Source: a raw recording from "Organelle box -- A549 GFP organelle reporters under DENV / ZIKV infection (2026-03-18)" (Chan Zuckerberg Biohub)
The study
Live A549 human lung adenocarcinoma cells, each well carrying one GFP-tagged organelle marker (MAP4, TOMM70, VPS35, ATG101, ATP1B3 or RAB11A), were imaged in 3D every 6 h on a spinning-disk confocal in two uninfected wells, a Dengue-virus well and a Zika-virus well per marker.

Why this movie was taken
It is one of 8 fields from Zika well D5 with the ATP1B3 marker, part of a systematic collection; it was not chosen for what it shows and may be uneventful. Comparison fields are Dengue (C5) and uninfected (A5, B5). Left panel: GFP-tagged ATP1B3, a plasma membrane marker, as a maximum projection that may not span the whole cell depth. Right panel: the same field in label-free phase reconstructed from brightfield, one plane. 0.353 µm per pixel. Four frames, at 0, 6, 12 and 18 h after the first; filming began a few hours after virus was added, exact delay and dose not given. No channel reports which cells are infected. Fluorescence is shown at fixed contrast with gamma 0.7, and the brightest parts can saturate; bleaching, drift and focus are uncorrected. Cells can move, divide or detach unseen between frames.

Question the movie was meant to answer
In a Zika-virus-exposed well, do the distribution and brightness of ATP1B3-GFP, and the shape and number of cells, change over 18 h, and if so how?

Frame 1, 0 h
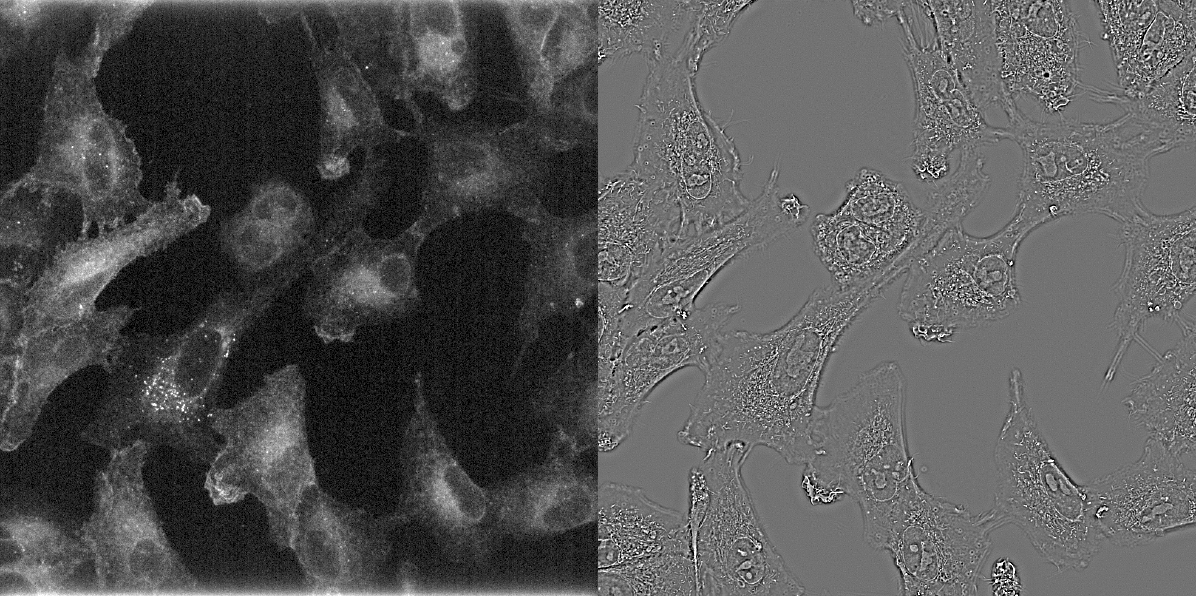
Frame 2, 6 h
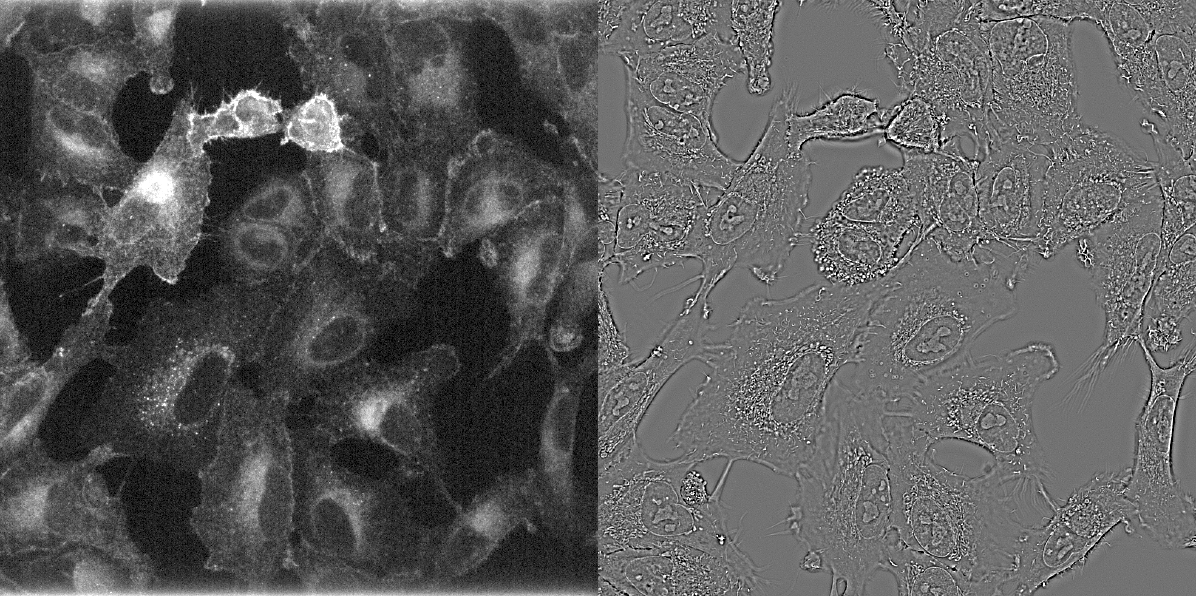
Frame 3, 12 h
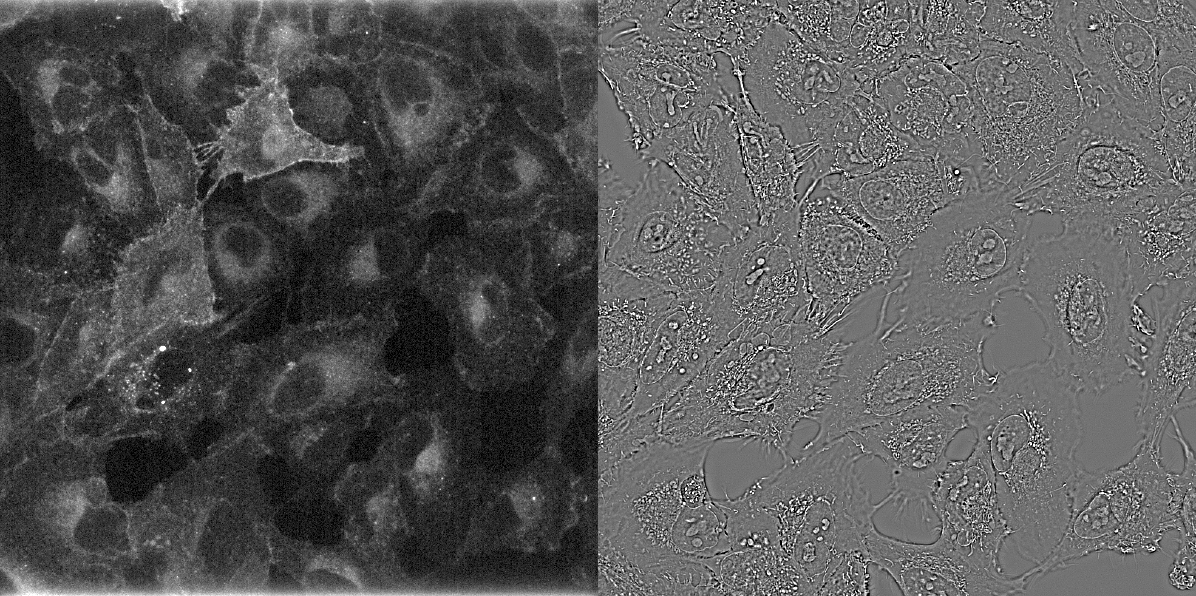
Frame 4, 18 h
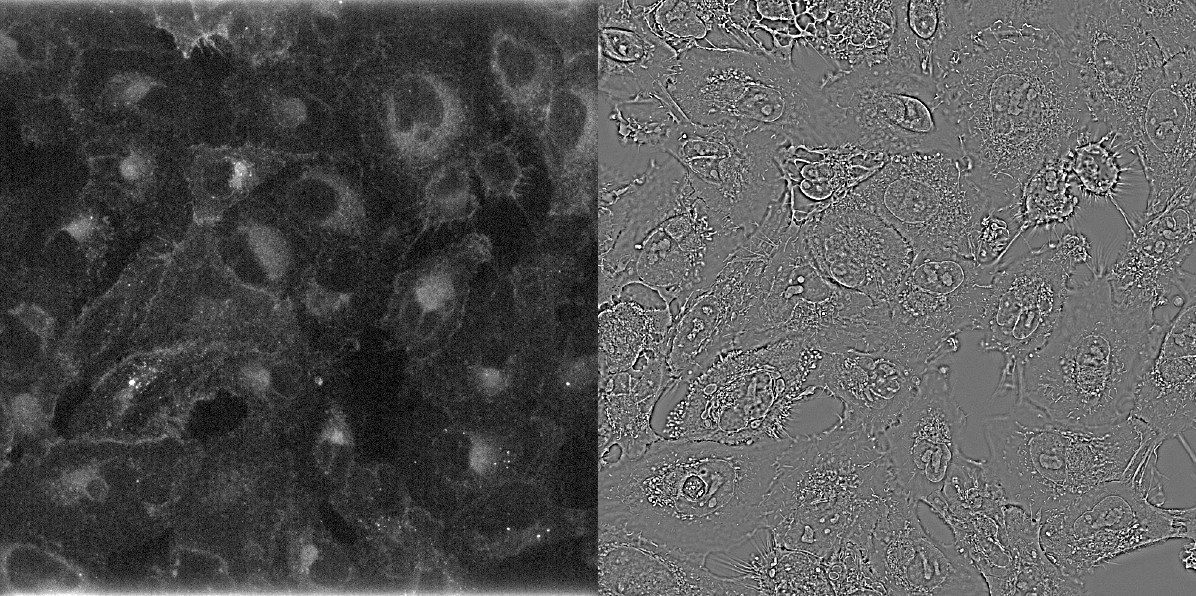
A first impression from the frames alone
A surface-bright triangular cell may become an edge-dim cell with a granular patch against its nucleus. Seen: at 12 h a triangular cell is outlined by strong ATP1B3, with a tail toward one side and fibres toward the flat neighbour below. At 18 h a roughly triangular cell close by has a similar sideways extension and lower corner, but faint borders and the field's clearest granular patch pressed against a nucleus. Its phase texture is coarse and vacuole-like. The shared outline supports a match but does not prove it. Known: Na,K-ATPase can be endocytosed, and Zika can produce ER-derived vacuoles. Inference: surface pump was internalised, or surface supply fell while protein was held in Golgi or altered ER.

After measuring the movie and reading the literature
Bright cell and patched cell: match unproven
A cell bright with sodium-pump protein and, six hours later, a dim cell with a tight bright patch beside its nucleus are both real but cannot be shown to be the same cell; by 18 h the Zika well's patches beside nuclei are smaller than in the uninfected fields measured, cause untested.

The test this finding most needs, following one cell from 12 to 18 h, cannot be run: frames are 6 h apart and phase matching failed for every cell tried. The conversion is therefore unproven.

Both cells are real. The 12 h triangle has rim median 278; the 18 h candidate has 112 and a granular 45 µm² patch carrying 23% of its signal. Three saturated pixels cannot create that patch, but a maximum projection could still merge a fold or overlying cell, and no z-stack was available. A dim spindle beside the triangle also resembles the candidate in phase texture, size and total signal.

If it is one cell, wholesale internalisation is not the simplest account. The triangle already had a broad perinuclear zone, 195 µm² at half height against 38 µm² later. The later core is brighter, 549 against 385, which allows some redistribution, but total signal is 2.8-fold lower. Golgi, endosome and ER cannot be told apart here.

The group comparison is more informative. At 18 h, after removing edges and peripheral spots by eye, 15 of 38 fluorescence maxima in three Zika fields are 60 µm² or smaller, against 1 of 29 in two uninfected fields and 1 of 10 in one Dengue field. Artificially dimming uninfected fields and adding noise did not produce the difference, and one uninfected field had equal coverage. Other results weaken it: sorting was unblinded, the unfiltered difference is smaller, a strict contrast cut gives no separation, and time courses are not always monotonic. All Zika fields share one well.

Dimming is also qualified. Median signal falls 26-34% in Zika and 24% in Dengue, with no fall beyond 1% uninfected. Mean field signal falls only 7-12% and 9%, while uninfected fields gain 25-33%. Cell spreading may contribute to the median change. Infection, synthesis and trafficking were not measured.

No paper accompanies the data. The nearest opened work reports perinuclear ER concentration in Zika infection; another reports Golgi expansion or dispersion, opposite in direction to what is measured here. Host translation repression could lower supply, and retention of the pump's beta subunit is known in alveolar cells under high CO2. Ten completed searches showed no report of ATP1B3 redistribution in Zika-infected cells; that is a limited search. Dense tracking, GM130 and viral staining, and replicate wells would decide it.

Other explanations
1. Two different cells (about 55%). For: the spindle fits in phase texture, size and sum. Against: it has no hot juxtanuclear zone at 12 h (157-187, flat).
2. Endocytosis of surface pump (about 10%). For: rim 278 to 112; patch core 549 against 385. Against: sum falls 2.8-fold rather than being conserved, and a zone existed beforehand. No surface-specific label.
3. Holding in Zika-altered ER (about 15%). For: perinuclear ER concentration is reported (PMC10754076). Against: those main compartments are 50-300 µm², mostly larger than this patch. No ER or viral label.
4. Fold or overlapping cell in the maximum projection (about 10% for this cell). Against: granular, abuts the nucleus, similar patches recur. The z-stack was not available, so not excluded.
5. Group difference from cell shape, density, focus or well-to-well variation (about 40%). For: one Zika well; projection collapses height; Zika phase texture also changes. Against: uninfected1_5 has equal coverage (0.93) without contraction.
6. Bleaching alone: unlikely, since uninfected fields on the same schedule do not dim.
Percentages for 1-4 concern the single cell and overlap; they are judgements.

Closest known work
Nearest: PMC10754076 (opened, passages). Same: Zika concentrates a membrane compartment near the nucleus (ER, 50-300 µm²). Differs: ER marker. Left as new: ATP1B3-GFP and its smaller juxtanuclear maxima in A549.
PMC8648732 (opened, passages): dengue/Zika expand or disperse GM130 Golgi at 48 h in other cells; opposite direction to contraction here.
PMC5225315 (opened, passages): dengue/Zika repress host translation in Huh7; could reduce supply; no ATP1B3.
PMC7073107 (opened, passages): high CO2 retains Na,K-ATPase beta in ER and lowers surface pump in alveolar cells including A549; no virus.
PMC7363852 (opened, keyword passages): pump inhibitors block Zika; no localisation result in the passages returned.
PMC8283768 (not opened): CO2-driven endocytosis of the beta subunit.
PMC8265652 (not opened): Zika unfolded protein response in A549.

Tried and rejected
Registration and template matching: no reliable identity. Percentile ratios and bright fraction: no clean separation. Peaks per field: confounded by cell number. High-contrast peak counts: inconsistent over time.
Against the group reading: the unfiltered 20 maxima include edges and peripheral spots, and give only 11, 12, 10 of 20 small in Zika against 4, 5 uninfected and 7 Dengue. With a contrast cut of 4.5, counts are 8, 1, 3 against 0, 3 and 1, which does not separate. Time trends are not always monotonic, and uninfected1_5 reached 55 and 67 µm² at 0 and 12 h under one setting. Mean signal falls little. By-eye exclusion was not blinded and was done at 18 h only.
One further literature search, on flavivirus vacuoles, was refused.

